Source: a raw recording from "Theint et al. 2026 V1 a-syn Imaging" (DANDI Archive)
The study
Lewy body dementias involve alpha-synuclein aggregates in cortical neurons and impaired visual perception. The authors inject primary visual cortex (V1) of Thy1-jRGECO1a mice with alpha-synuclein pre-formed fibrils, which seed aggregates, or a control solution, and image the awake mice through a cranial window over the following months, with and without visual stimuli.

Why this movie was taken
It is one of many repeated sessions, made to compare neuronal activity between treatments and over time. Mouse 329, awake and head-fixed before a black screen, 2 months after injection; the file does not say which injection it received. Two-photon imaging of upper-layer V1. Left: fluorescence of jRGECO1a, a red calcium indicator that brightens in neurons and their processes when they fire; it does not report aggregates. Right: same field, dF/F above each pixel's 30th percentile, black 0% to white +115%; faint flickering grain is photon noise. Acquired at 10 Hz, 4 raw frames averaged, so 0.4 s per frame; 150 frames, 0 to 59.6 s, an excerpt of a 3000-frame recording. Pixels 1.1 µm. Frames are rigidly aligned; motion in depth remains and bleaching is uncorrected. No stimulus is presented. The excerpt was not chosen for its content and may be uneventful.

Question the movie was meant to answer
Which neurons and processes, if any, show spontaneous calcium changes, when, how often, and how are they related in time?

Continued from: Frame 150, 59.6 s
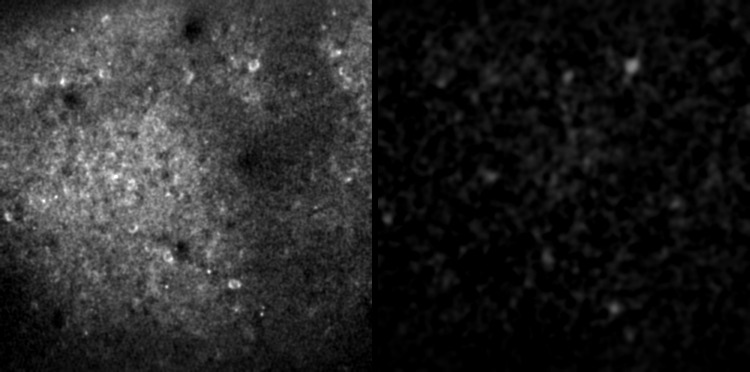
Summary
In this awake mouse, V1 neurons receive ongoing cortical, thalamic and perhaps arousal-related input even in darkness. When they spike, calcium enters and jRGECO1a brightens until the calcium is cleared, within a frame or so once firing stops [PMC6181368]. Over the minute, most of the patch stayed quiet while a few somata at a time brightened briefly. The main exception came at 13.6 s, when five somata spread over more than 100 µm fired almost together. Three of them kept firing, with shared dips, until about 20 s. Neuropil rises of about 5 to 18%, most of them under a second, came near 4, 11.6, 13.6, 23, 33, 40, 42.8, 45 and 47.6 s, with near silence between, for example at 9.2, 21.6 and 42.0 s.

Vessels, small puncta, resting rings and dark cell centres kept their places and contrast throughout, including when somata flared beside them. Firing therefore explains nearly all the appearing and disappearing cells, many of which are hardly visible at rest. Small depth shifts cannot be excluded.

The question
Largely answered for this minute. Roughly a hundred sites show spontaneous rises, mostly 0.4 to 1.6 s long (median 0.8 s), typically once and at most about eight times a minute; the exact count depends on threshold. Clear repeaters include the left-edge, upper-middle and upper-right somata and both adjacent left-neuropil somata (lower: 40.8 and 55.6 s; upper: 23.2, 42.8, 45.2 and about 50 s). Timing is mostly staggered, but some groups are related beyond chance alignment. The 13.6 s ensemble members correlate at about 0.6 to 0.9 and the left-edge and upper-middle cells at 0.77, firing together near 2 to 4, 10 to 13, 44.0 and 58.4 s. These come from one minute and were picked afterwards, so they need testing in the full recording. Processes are active too: dendrites on both ends of an elongated neuron at 40.0 s, and an ascending dendrite and a second neurite during the 13.6 s event. With treatment unknown, nothing here bears on alpha-synuclein.

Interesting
First, the 13.6 s ensemble outlasts the neuropil wave that accompanies its onset. Broad input may have ignited a recurrently connected group that then sustained itself, as coactive groups in unstimulated visual cortex might [PMC8376248], or the cells may share a lasting private input. Confidence is high that they fired together, low on the cause. Seeing whether the same cells recur together over all 3000 frames, and exciting one of them optically, would test this.

Second, the two adjacent left-neuropil neurons mostly burst at different times, with no correlation beyond chance. They may receive different inputs or belong to different subnetworks. Confidence is moderate that they fire separately, low on the cause. Cross-correlating their full traces and comparing visual tuning would test this.

Third, neuropil rises come with more active somata, while non-responsive puncta stay steady, so they probably report shared activity rather than motion or laser power. Arousal is one candidate driver, but in other work running in darkness left most V1 excitatory cells unresponsive [PMC5030095]. Confidence is moderate that the rises are neural, low on their source. Simultaneous pupil and locomotion tracking, with a calcium-insensitive second-colour reference, would tell.

